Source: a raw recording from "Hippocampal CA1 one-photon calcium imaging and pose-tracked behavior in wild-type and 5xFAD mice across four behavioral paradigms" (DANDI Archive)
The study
The authors imaged dorsal CA1 through a GRIN lens with a head-mounted miniscope in freely moving mice, in three open-field versions and a contextual fear task. In the plain open field and fear task, wild-type and 5xFAD (Alzheimer's model) mice received saline or the NMDA-receptor antagonist MK-801. The collection is for asking how CA1 cells represent place, movement, objects and context across days, genotypes and treatments.

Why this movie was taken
It is one recording of many, a saline control: wild-type male F40, 11 months, day 2 of 3 in a round 98 cm arena. GCaMP6s brightens as calcium rises in active neurons. Left: fluorescence, fixed contrast. Right: local dF/F above each pixel's 30th percentile, diffuse background removed, black 0 to white +34.9%; field-wide changes show only on the left. The clip lasts 59.43 s (178 frames, about 0.34 s apart, each averaging 10), starting 129 s into the session, about 5 min after injection; 2.49 µm per pixel. Motion-corrected by the authors; lossy compression leaves blocky texture. Scored behaviour: by the wall throughout; mean speed 0-5 cm/s, highest at about 6-12 s; motionless 3.0-4.2 s; rearing 6.5-7.2, 57.4-58.3 and 58.7-59.4 s. The clip was not chosen for its content.

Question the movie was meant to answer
Which parts of the CA1 field change in calcium signal, when, and is there any relation to the mouse's movement or rearing?

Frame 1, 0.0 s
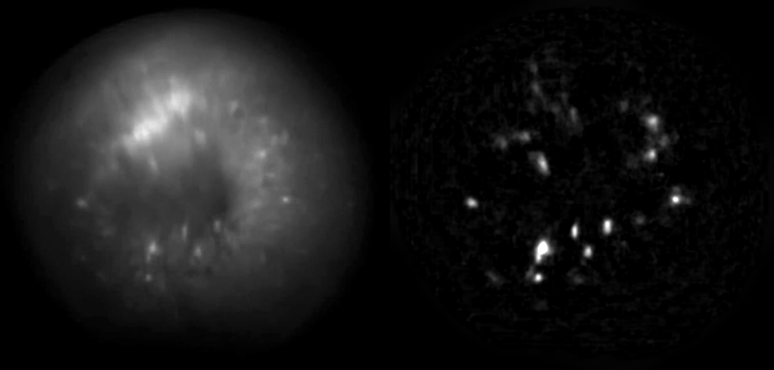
Dorsal CA1 is a sheet of tightly packed pyramidal cells driven by CA3 and entorhinal cortex and held in check by local interneurons. In other work, most of these cells are silent at any moment, and some fire in bursts at particular places, so a mouse moving through an arena recruits a changing, sparse set. Spikes open voltage-gated calcium channels, and GCaMP6s reports the calcium as brightening that outlasts a burst by a second or more. This saline-treated wild-type mouse, keeping to the wall, lets us ask which cells become active and whether they follow its movement or rearing.

CA1 is already sparsely active: about a dozen compact, probably somatic sources stand above their own baselines, scattered in a loose ring around a dark, quiet centre. The strongest lie in the lower cluster, with others along the right side and one isolated at the left. One frame cannot tell rising calcium from the tail of an earlier burst. The brightest raw band, at the upper left, is only weakly raised in dF/F, so its brightness is mostly steady fluorescence, perhaps dense expression or out-of-focus tissue. The dark centre could reflect a vessel, poor focus or few labelled cells.

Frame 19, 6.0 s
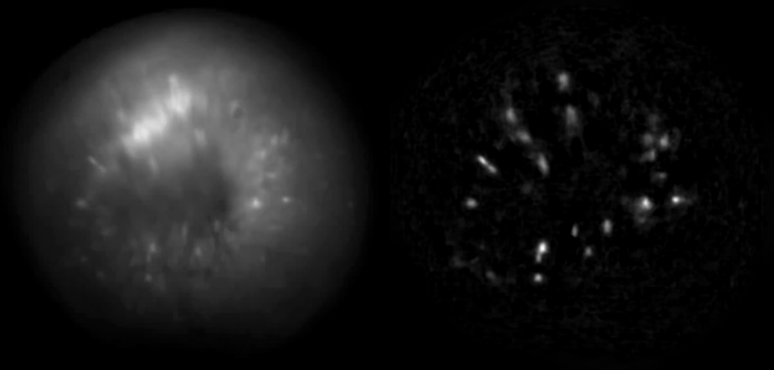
CA1 is handing activity from one small group of cells to another, with abrupt onsets and slow fading. The lower cluster dims gradually across the six seconds, which answers the earlier question: those cells were past their peak. That is slow for a single GCaMP6s transient, so they probably kept firing at a falling rate or had loaded heavily with calcium.

Meanwhile a silent source on the left switches on between 2 and 3 s and then fades slowly, as expected when a burst opens calcium channels quickly and clearance lags. Its thin shape, pointing toward the centre, could be a dendrite or a cell body stretched by the GRIN lens. A right-side cell rises in two steps, at about 4.0-4.4 s and 5.4-5.7 s, which suggests two bursts, and an upper source joins by 6 s. The whole field also brightens briefly, by about 6%, near 2.4 s, so the left onset may share a moment of raised input.

The left source starts just before the motionless bout (3.0-4.2 s) and the right-side cell starts near its end, while mean speed is still about 0 cm/s. Neither locomotion nor rearing can therefore have triggered them, although small head or body movements are not scored.

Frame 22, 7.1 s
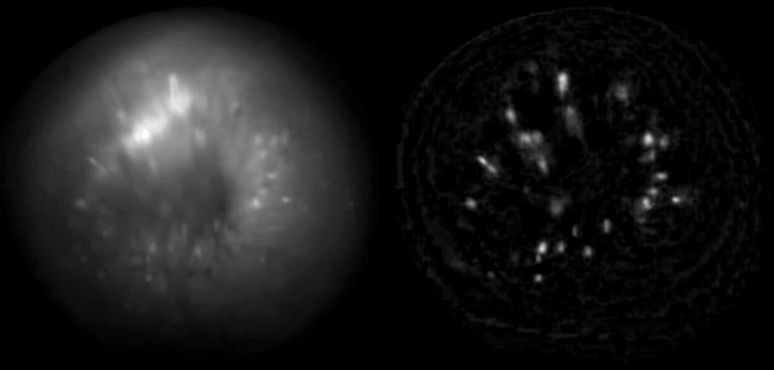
CA1 is entering a field-wide rise in fluorescence as the mouse speeds up and rears, and a new set of cells is recruited on top of it. Raw fluorescence across the field climbs from about 5.7 s, before the rear scored at 6.5 s, and is about 12% above its quiet level by 7.1 s. The tissue does not shift sideways, so this is probably calcium in neuropil and out-of-focus cells, although a small focus or illumination change is not excluded. The dF/F view subtracts it, so single cells must be judged separately.

A cell in the upper right-hand group jumps between 5.7 and 6.4 s, and the uppermost source climbs to about 6.7 s. Then four sources rise nearly together, from 6.7 to 7.1 s: a small cell beside the strongest lower cell, a small one on the right, a diffuse one toward the upper right and a blurred one inside the dark centre. The two brightest right-hand cells are already dimming.

The centre is therefore not devoid of active cells; poor focus or shading now seems likelier. The first rises precede rearing, so it cannot have triggered them. The later four begin within about 0.6 s of its onset, but speed is rising too.

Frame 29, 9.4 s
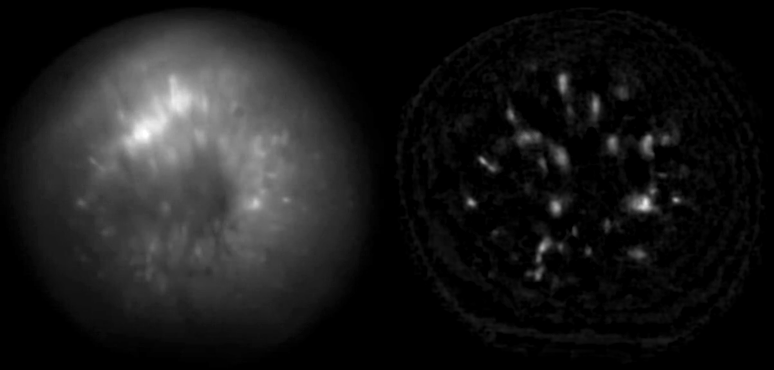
CA1 is replacing part of its active set while the mouse is in its fastest stretch, no longer rearing, and the whole field stays bright. Raw fluorescence climbs to about 18% above its quiet level and holds, so diffuse calcium, probably from neuropil and out-of-focus cells, is raised along with single cells. The blurred source in the dark centre jumps by about 7.4 s, holds past 8 s, then eases down, so it is a real transient, probably from a cell slightly out of focus.

A second, larger wave follows between 8.1 and 8.7 s. Calcium rises in widely separated sources: two in the upper field, one inward of the upper right-hand group, a diffuse one at the lower right, and the mid-right cluster, which keeps climbing to 9.4 s and brightens in raw fluorescence too. Its breadth suggests several neighbours firing, or one bright cell with scattered light. Meanwhile the thin left source, the streak below the uppermost source and several small lower cells fade.

This wave begins about a second after rearing ended, too late for indicator lag alone. Scattered recruitment fits place cells entering their fields, but the field-wide rise makes shared movement- or arousal-related input a stronger candidate than single cells would suggest.

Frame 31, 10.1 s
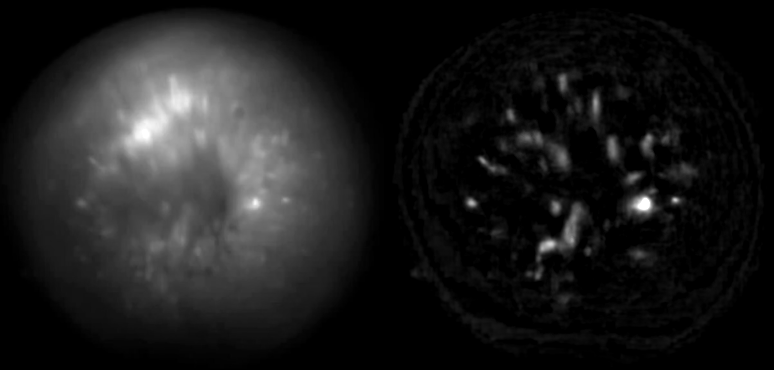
One CA1 cell now dominates, a fresh group is recruited nearer the centre, and diffuse fluorescence approaches its highest level. The mid-right source sharpens from a broad patch into one compact peak that reaches the dF/F display ceiling and brightens in the raw view, favouring a single strongly firing cell with a halo over several equal neighbours. A climb lasting about two seconds suggests repeated bursts adding calcium faster than the cell clears it.

Between the blurred central source and the lower cluster, a long streak starts faintly at 9.7 s and is strong by 10.1 s. It is much longer than a pyramidal soma, so it is probably several adjacent cells, or dendrites, blurred by the lens. The adjoining lower-cluster source brightens again, and two weaker sources appear near the dominant cell.

The raw field brightens further to about a quarter above its quiet level, most strongly in the centre and lower field. That uneven rise suggests diffuse calcium rather than brighter illumination alone. The dF/F view removes it, so the fading central, uppermost and lower-right sources show local decline without ruling out a shared rise underneath.

The mouse is still in its fastest stretch and not rearing, so both signals fit movement or changing place, not rearing.

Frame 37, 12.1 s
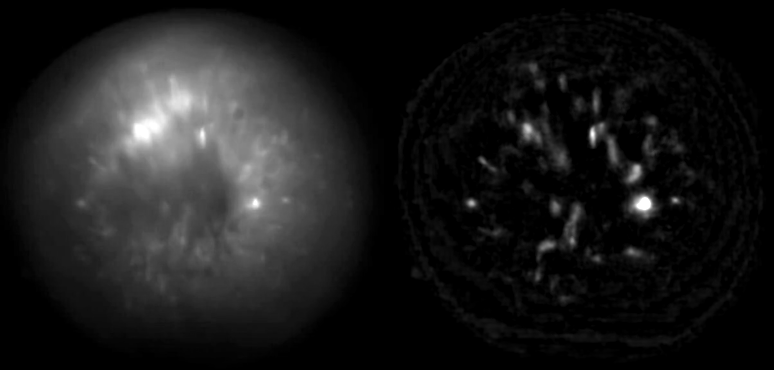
CA1 keeps one cell strongly active while handing the rest of its activity to a new scattered group, and the diffuse rise passes its peak. Raw fluorescence across the field tops out near 10.4 s, about a quarter above its quiet level, and is still about 20% up at 12.1 s. The dominant mid-right cell stays at the dF/F ceiling throughout; its bright core enlarges until about 11 s and has shrunk by about a fifth by 12.1 s, so its firing probably peaked and began to fall.

A previously quiet upper-central cell begins to brighten at about 10.7 s and climbs to a narrow peak by 11.8 s, also clear in raw fluorescence. Its stepwise rise over about a second suggests several bursts. From about 11.4 s, a compact source emerges from a diffuse patch in the upper-left bright band, so that band holds at least one active cell as well as steady fluorescence. The source just above the dominant cell brightens and extends upward by 12.1 s, probably as a neighbour joins.

The central streak, lower cluster and upper right-hand group decline. This turnover comes late in the fastest stretch without rearing, fitting changing place or movement, which remain inseparable here.

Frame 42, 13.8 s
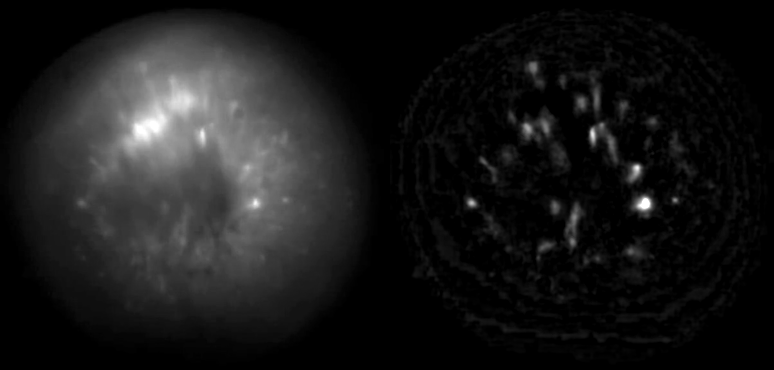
CA1 is easing out of the burst of recruitment that accompanied the fastest movement: diffuse fluorescence is falling, most active cells are clearing calcium, and new recruits are weak. Raw fluorescence drops from about 20% to about 13% above its quiet level as speed falls, a slow decline that GCaMP6s clearance would produce. The dominant mid-right cell still reaches the dF/F ceiling, but its saturated core shrinks steadily from 12.1 to 13.8 s, so its firing has probably fallen below what is needed to offset clearance. The upper-central cell, the lower cluster and the lower-right source also dim gradually.

Recruitment has not stopped. The source above the dominant cell concentrates into a bright upper spot by about 12.8 s, also visible in raw fluorescence, then slips back. A diffuse source right of the upper-central cell rises and fades, and two weak upper sources strengthen by 13.8 s.

The decline follows the end of the fastest stretch, at about 12 s, with no rearing. Because the whole field and single cells fall together, reduced movement-related drive fits well, but cells leaving their place fields, or simple decay after earlier bursts, would look alike in any one cell.

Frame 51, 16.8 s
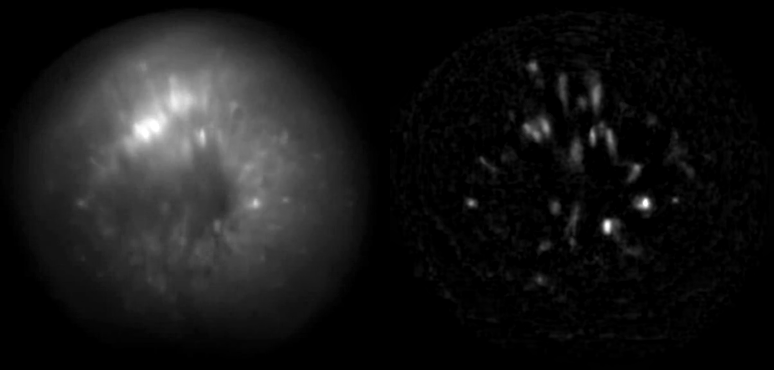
CA1 keeps clearing calcium from its earlier active set, then re-recruits a strong cell although the fastest running and the rearing are well past. Raw fluorescence across the field falls to about 5% above its quiet level. The dominant mid-right cell shrinks further but stays bright, and the central streak, upper-central cell and the source above the dominant cell also fade over about three seconds. This gradual, staggered decline fits slow GCaMP6s clearance, with some residual firing possible in the dominant cell.

Recruitment is weak at first: an elongated upper source strengthens by about 14.8 s, the upper-left pair broadens by 15.4 s, and a small cell below the lower cluster rises at about 15.4 s, then fades. Then a cell between the streak and the dominant cell switches on at 16.1 s and nears the dF/F ceiling by 16.8 s, also appearing in raw fluorescence, so it probably fired a strong burst. It lies where one of the bright lower cells was at 0 s and had gone dark by about 12 s, so CA1 is reusing it rather than adding a new member. A blurred source below the upper-central cell joins at 16.1 s, and a thin upper one by 16.8 s.

Strong recruitment therefore does not require rearing, peak speed or a rising field-wide signal; a place-related input is possible, but position is not shown.

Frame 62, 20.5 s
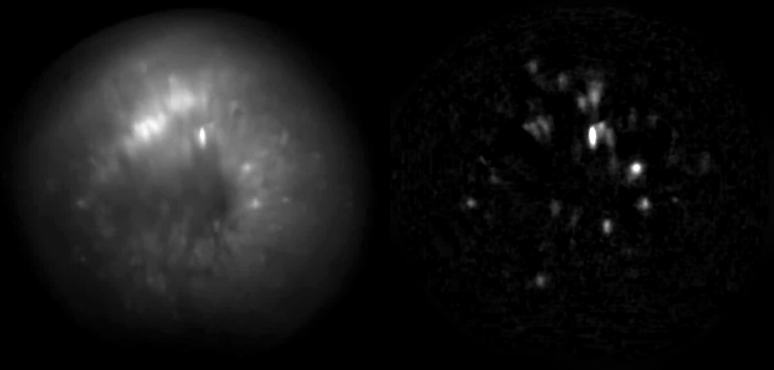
CA1 first goes quiet, then re-recruits two cells that probably fired together earlier. Until about 19.1 s no strong new source appears: the dominant mid-right cell, the cell that burst at 16.1 s, the streak and the upper-left pair all dim over two to three seconds, as expected if firing has largely stopped and calcium is being cleared.

Between 19.1 and 19.8 s, the upper-central cell jumps to the dF/F ceiling and brightens in raw fluorescence, while its arch-shaped neighbour changes little, so the new calcium is largely confined to one cell. The source above the dominant cell rises alongside it and reaches the ceiling by 20.5 s. An upper source then broadens, and the small cell below the lower cluster returns.

The two leading cells also rose within about a second of each other near 11-13 s. Their joint return suggests shared input, possibly from a revisited place, but two coincidences are weak evidence. No rearing is scored here, and this is outside the fastest stretch.

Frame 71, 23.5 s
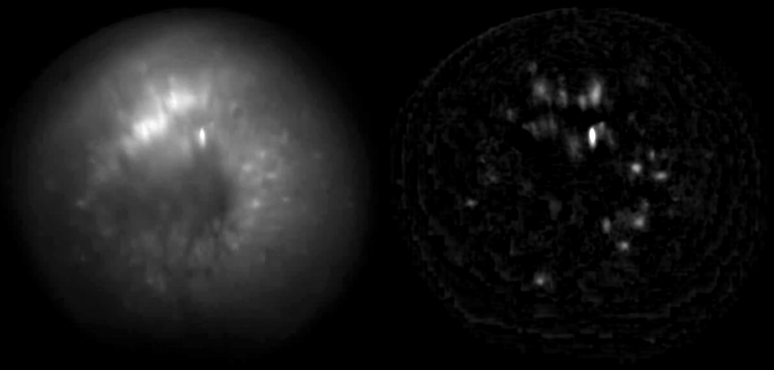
CA1 holds one cell strongly active while its earlier partner falls away, then recruits several new sources almost together. The upper-central cell remains at the dF/F ceiling, but its saturated core shrinks by about a third from 20.8 s and its raw peak slips by roughly a tenth by 23.5 s. That is much slower than the decay of most cells here, so it is probably still firing, at a falling rate. The source above the formerly dominant mid-right cell peaks near 20.5-20.8 s and then dims steadily, so even if shared input started both cells, their later firing differs.

Recruitment begins modestly at 22.2 s with a small cell beside that fading source. Between 22.8 and 23.5 s, calcium rises in another right-hand cell, in two sources at the lower right, one with a diffuse halo, and in an upper-left source, while the small cell below the lower cluster brightens again. Raw fluorescence across the field rises at the same moment, to about 9% above its quiet level, without any sideways shift of the tissue. Shared diffuse calcium could therefore contribute to the weaker changes; the compact rises stand out from it as separate cells.

This wave comes without scored rearing and outside the fastest stretch, so neither is required for near-synchronous recruitment.

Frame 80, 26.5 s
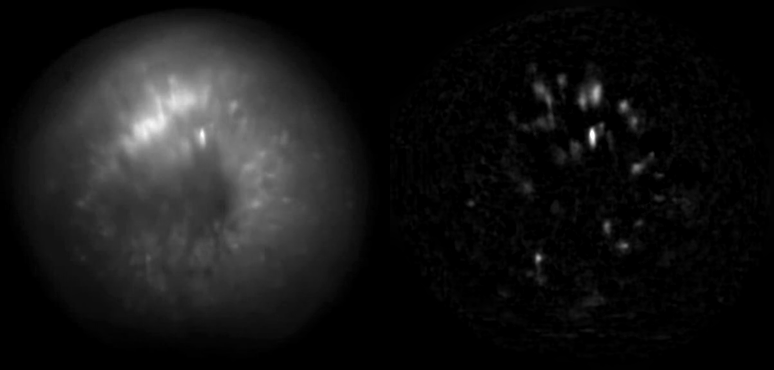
CA1 is clearing calcium from the previous near-synchronous wave while recruiting cells in ones and twos. The compact right-hand and lower-right sources from that wave dim gradually over about two to three seconds, as expected of real GCaMP6s transients. One lower-right source loses its diffuse halo by 24.2 s as field-wide fluorescence falls back, but keeps a compact core that fades through 26.2 s; the core is probably a cell and the halo shared diffuse signal.

Recruitment continues elsewhere. By 24.2 s a thin strand extends from the upper-left source toward the centre, perhaps a dendrite or a second, blurred cell. A source just above the small lower cell appears at 24.8 s, peaks near 25.5 s and then fades; it lies at the lower end of the cluster that was brightest at 0 s, so it is probably a returning cell. Two adjacent upper-right sources switch on together by 26.2 s, the brighter also visible in raw fluorescence. The upper-central cell still touches the dF/F ceiling after more than six seconds, but its saturated core keeps shrinking, so any continued firing is waning.

None of this accompanies scored rearing or the fastest movement; place-related turnover remains possible but untested.

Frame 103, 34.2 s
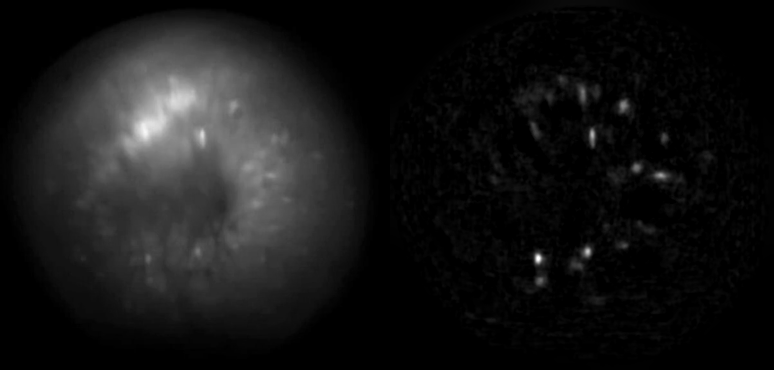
CA1 is slowly releasing its longest-active cell while reusing several cells that fired earlier. The upper-central cell leaves the dF/F ceiling at about 30 s and dims through 34.2 s. Even then its raw rise has fallen by less than half since 21 s, whereas most cells here halve in five to six seconds, so it probably kept firing at a falling rate. The paired upper sources fade with it.

Meanwhile a lower-right cell re-brightens by 29.2 s, alongside an upper-left source with a diffuse tail. A compact cell between the small lower cells and that lower-right cell appears at 30.2 s, reaches the ceiling by 30.6 s and decays from about 31.6 s, also showing in raw fluorescence; it was active at 0 s too. The upper of the two small lower cells fires in distinct episodes, jumping at about 29.5 s, falling by 33.2 s and jumping again at 33.9 s, which looks like separate bursts rather than one long transient.

Two right-hand cells rise together at about 30.6 s; the outer one fades and returns from 33.6 s. One of the upper-right pair returns at 31.9-32.2 s. Raw fluorescence across the field stays near its quiet level, so this staggered reuse needs neither scored rearing, fastest movement nor a field-wide rise; revisited place or recurrent network input could explain it.

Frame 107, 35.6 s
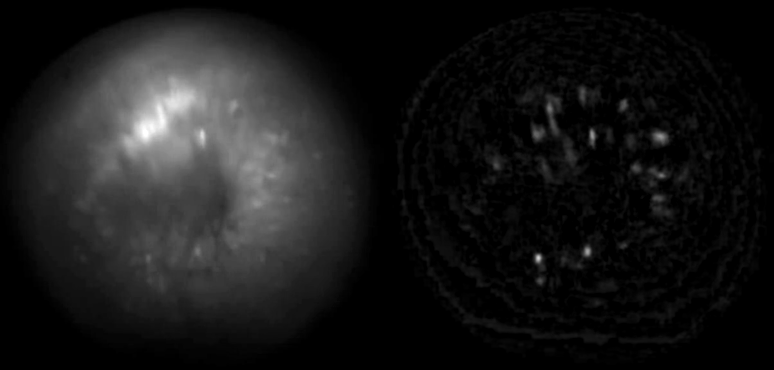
CA1 is beginning a second field-wide rise in fluorescence and recruiting a new group across its upper and right-hand parts, while the lower cells let calcium fall. From 34.9 s, one upper-right cell brightens steadily to 35.6 s and the upper-left source broadens, perhaps as a neighbour joins. A weak right-hand pair follows by 35.6 s. The two lower cells, the flat right-hand source and the upper-central cell dim gradually, consistent with GCaMP6s clearance after firing drops.

A long, thin streak beside the upper-left source appears at 35.3 s and strengthens by 35.6 s, while the gap inside the raw bright band fills in. It is too long for one soma, so it may be a dendrite or several blurred active cells. The raw field climbs from about 2% to 12% above its quiet level from 34.6 s with no sideways shift of the tissue, so shared neuropil calcium probably contributes, though a small focus change is not excluded; the compact upper-right rise amid dimming cells is more securely neuronal.

No rearing is scored. Mean speed has edged up to about 2 cm/s, so weak movement may accompany this rise, though it is well below the fastest stretch.

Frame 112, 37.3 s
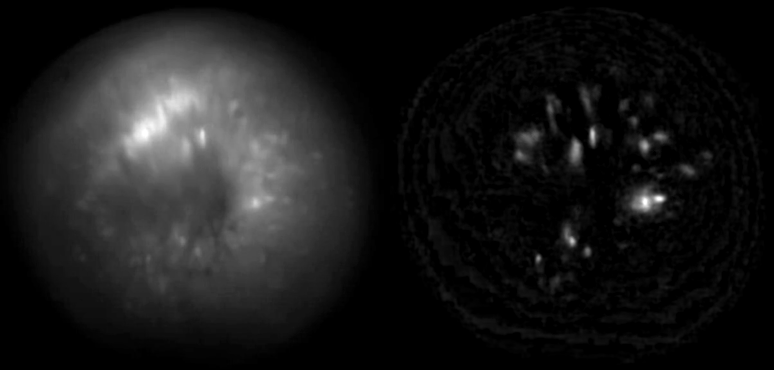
CA1 is recruiting a near-synchronous wave that appears to reuse part of the group active near 10-13 s, again while the whole field is bright. At 36.3 s, calcium jumps in a source below and left of the upper-central cell, in the streak between the centre and the lower cluster, and in a flat mid-right source, while the upper-left patch broadens and the upper-central cell itself briefly re-brightens. Beside that flat source, a diffuse glow climbs for about a second and sharpens by 37.3 s into a peak at the dF/F ceiling, also clear in raw fluorescence. This is probably the formerly dominant cell firing repeated bursts again. An inner upper-right cell rises as its neighbour dims, and the two small lower cells keep fading.

The lower part of the long upper-left streak resolves into the new source at 36.3 s while the upper part persists, so that streak was probably more than one structure.

Raw fluorescence reaches about 15% above its quiet level by 37.3 s, and mean speed is about 3 cm/s, the highest since the fastest stretch. The partial return of this group without rearing therefore fits modest movement as well as shared input or a revisited place; position is not shown.

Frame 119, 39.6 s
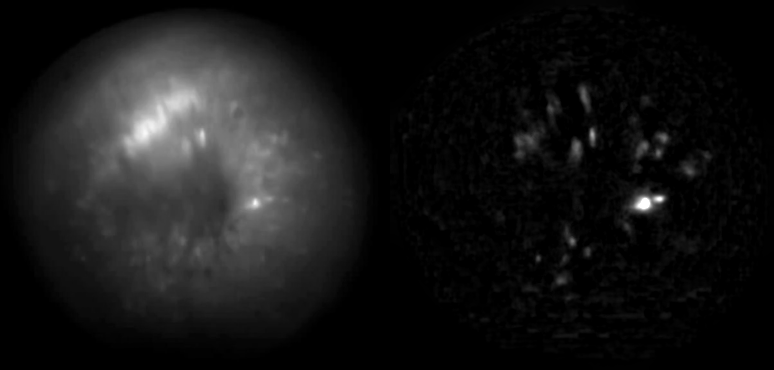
CA1 is concentrating its activity in one cell while the rest of the recent wave and the field-wide signal clear. The mid-right cell's saturated core expands from 37.3 to about 38.3 s, then shrinks by nearly half by 39.6 s, with the raw peak following. It probably fired repeated bursts for about a second, then less. Raw fluorescence across the field falls as this core grows, from about 15% to a few percent above its quiet level by 39.6 s, so the cell's rise is its own and not a shared brightness change. Its flat neighbour stays bright, dimming slightly.

As at 9-10 s, a broad glow precedes the compact peak, and here it contracts while the core remains saturated. Simple scattered light from the cell would have grown with it, so out-of-focus neighbours or local neuropil may contribute; both glows came during field-wide rises, which supports this.

The central streak, the small lower cells and the source below the upper-central cell fade gradually. New recruitment is weak: a source below the lower cluster strengthens by 38.9 s, and the upper right-hand group gains faint members by 39.3 s. No rearing is scored.

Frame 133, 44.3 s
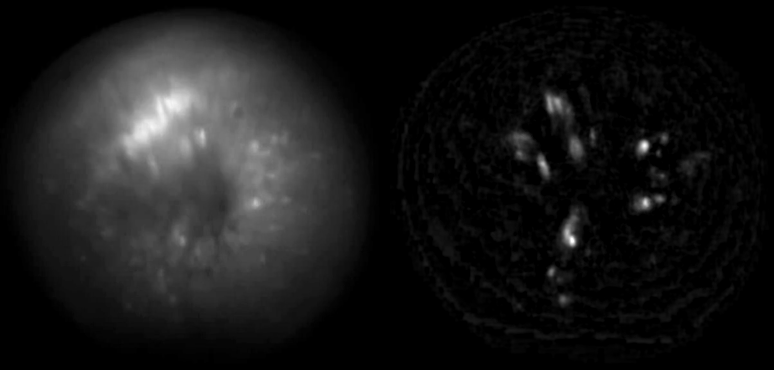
CA1 is passing activity from one dominant cell to a staggered series of others. The mid-right cell's saturated core shrinks away over nearly five seconds, so its firing has probably fallen and GCaMP6s is reporting slow calcium clearance. Between 40.6 and 41.3 s the inner upper-right cell switches on while its close neighbours change little. It reaches the dF/F ceiling at 41.6 s, then eases. A thin upper-left source, which was also active in the first seconds, rises in two steps, at 40.3-40.6 s and 42.3-43.0 s, as expected of two burst episodes.

An upper source strengthens by 43.3 s. From 43.6 s the central streak returns, and by 44.3 s it has a bright compact spot at its lower end, perhaps a cell body with a dendrite or blurred neighbours above. Two lower sources also strengthen. Raw fluorescence across the field rises then, to about 9% above its quiet level, so shared diffuse calcium may add to the broader rises, but the compact spot is also clear in raw fluorescence.

The streak now rises while the mid-right cell fades, weakening my suggestion that they belong to one returning group. No rearing or fastest movement coincides.

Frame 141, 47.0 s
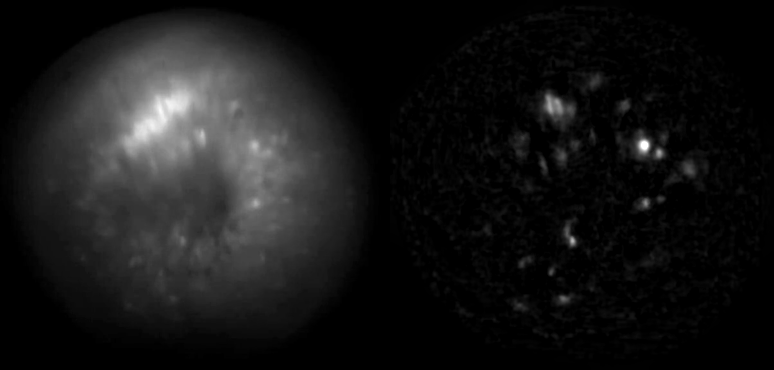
CA1 is re-exciting one right-hand cell while most of the group active at 44 s clears calcium. The inner upper-right cell, which had eased after its peak near 42 s, brightens again from about 45.3 s. Its core reaches the dF/F ceiling and enlarges to about 46.5 s, then holds, so it probably fired a second series of bursts. By 46.7 s its small lower neighbour and a diffuse source farther right also rise, perhaps through shared input. Raw fluorescence across the field falls back meanwhile, from about 9% to 3% above its quiet level, so a shared brightness change does not explain this rise.

The mid-right cell, the thin upper-left source and the central streak dim gradually. The streak loses its diffuse upper part first, along with the field-wide signal, but keeps its compact lower spot, supporting a cell body there; the upper part may be blurred neighbours or neuropil. New recruitment elsewhere is weak: two lower sources remain raised at 45.3-45.7 s, and a blurred source below the upper-central cell appears by 46.0 s.

The second rise occurs without scored rearing and outside the fastest stretch.

